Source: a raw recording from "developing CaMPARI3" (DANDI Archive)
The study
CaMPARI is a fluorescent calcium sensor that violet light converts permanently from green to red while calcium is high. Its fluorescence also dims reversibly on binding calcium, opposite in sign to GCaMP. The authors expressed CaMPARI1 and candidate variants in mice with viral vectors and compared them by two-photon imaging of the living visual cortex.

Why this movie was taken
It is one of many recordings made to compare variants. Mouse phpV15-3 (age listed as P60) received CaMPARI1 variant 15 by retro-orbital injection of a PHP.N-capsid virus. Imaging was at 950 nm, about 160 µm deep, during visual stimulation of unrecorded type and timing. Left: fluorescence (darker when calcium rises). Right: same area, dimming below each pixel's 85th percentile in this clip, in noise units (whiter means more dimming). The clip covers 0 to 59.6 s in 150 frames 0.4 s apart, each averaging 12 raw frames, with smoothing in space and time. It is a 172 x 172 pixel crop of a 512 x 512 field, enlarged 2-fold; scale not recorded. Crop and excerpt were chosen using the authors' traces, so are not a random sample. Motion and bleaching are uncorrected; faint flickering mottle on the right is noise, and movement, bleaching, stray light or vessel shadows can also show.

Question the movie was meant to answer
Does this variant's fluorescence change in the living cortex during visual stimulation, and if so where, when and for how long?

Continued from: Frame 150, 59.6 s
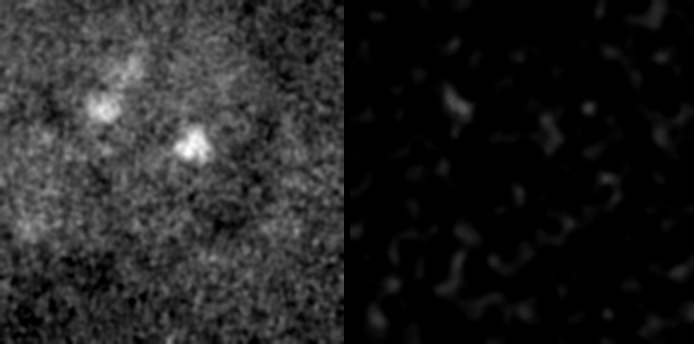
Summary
Cortical neurons, probably in layer 2/3, carry CaMPARI1 variant 15, which dims when calcium admitted during spiking binds it and brightens as calcium is cleared. Two cell bodies are bright, with a fainter one beside the first. That first neuron goes through about six dimming episodes. The first begins near 5 s and has two steps, with low points near 8 and 11.6 s; full brightness returns by about 18 s. A second starts near 19 s and peaks around 21 s. Less than half of it has recovered when the third and strongest starts at 23.2 s. That one is deepest at 24.8 to 25.2 s, with about 60 percent of the soma's brightness above its surroundings lost; most of it ends by about 29 s, and full brightness returns by 33 to 34 s. Further episodes peak near 38.4, 50.8 and 57.4 s, with a small extra dip near 42.4 s. After the fourth the soma never regains full brightness: it settles about 15 percent low at 45 to 48 s, and about 30 percent low as the clip ends. Repeated spike trains probably drive the episodes. The other bright neuron dims by about 10 to 15 percent during the first, second, third and sixth.

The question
Partly. Variant 15's fluorescence does change in living cortex: one soma dims repeatedly, for about four to nine seconds per episode, by roughly 35 to 60 percent of its brightness above the surroundings. The third episode (23.2 to 29.2 s) is the best evidence, because the second bright neuron loses only about a tenth. Sideways tissue movement is too small to cause any of the six, but focus changes were not measured. Weak field-wide dimming accompanies several episodes and adds to the second one's peak. Calcium is the likeliest cause, but there is no independent calcium measure. Other work at 950 nm saw CaMPARI1 dim in some visual cortex neurons during 4 s drifting gratings (PMC9871923). Here, without stimulus timing, the movie cannot show that vision caused any episode, and one chosen crop cannot rank the variant.

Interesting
1. The second bright neuron dims weakly in step with the first in four episodes, but hardly in the fourth and fifth. After allowing for the background the two still vary together. Shared drive with different tuning would fit; focus changes common to both somata could too. I am fairly sure of the co-variation, not its cause. Timed gratings of several orientations, with a calcium-insensitive reference protein, would test it.

2. The third, largest episode begins before the second has cleared. Residual calcium or bound sensor could add to new entry, or spiking could simply be stronger. I am confident of the order, unsure of the mechanism: the sixth also follows a short gap but stays smaller. Cell-attached recording during imaging, with paired spike trains at varied gaps, would separate these.

3. Recovery differs between episodes. The third pauses near 27 s and again from 29.6 to 31.6 s before returning fully, while the fourth falls steadily, is interrupted near 42 s, and then stays low. Continued sparse spiking or slow calcium unbinding, known for CaMPARI1 (PMC6202339), could hold the signal down; bleaching or focus in that one cell could explain the last shortfall. I am fairly confident of the differences and unsure of their cause. Simultaneous spike recording with a reference protein would decide.

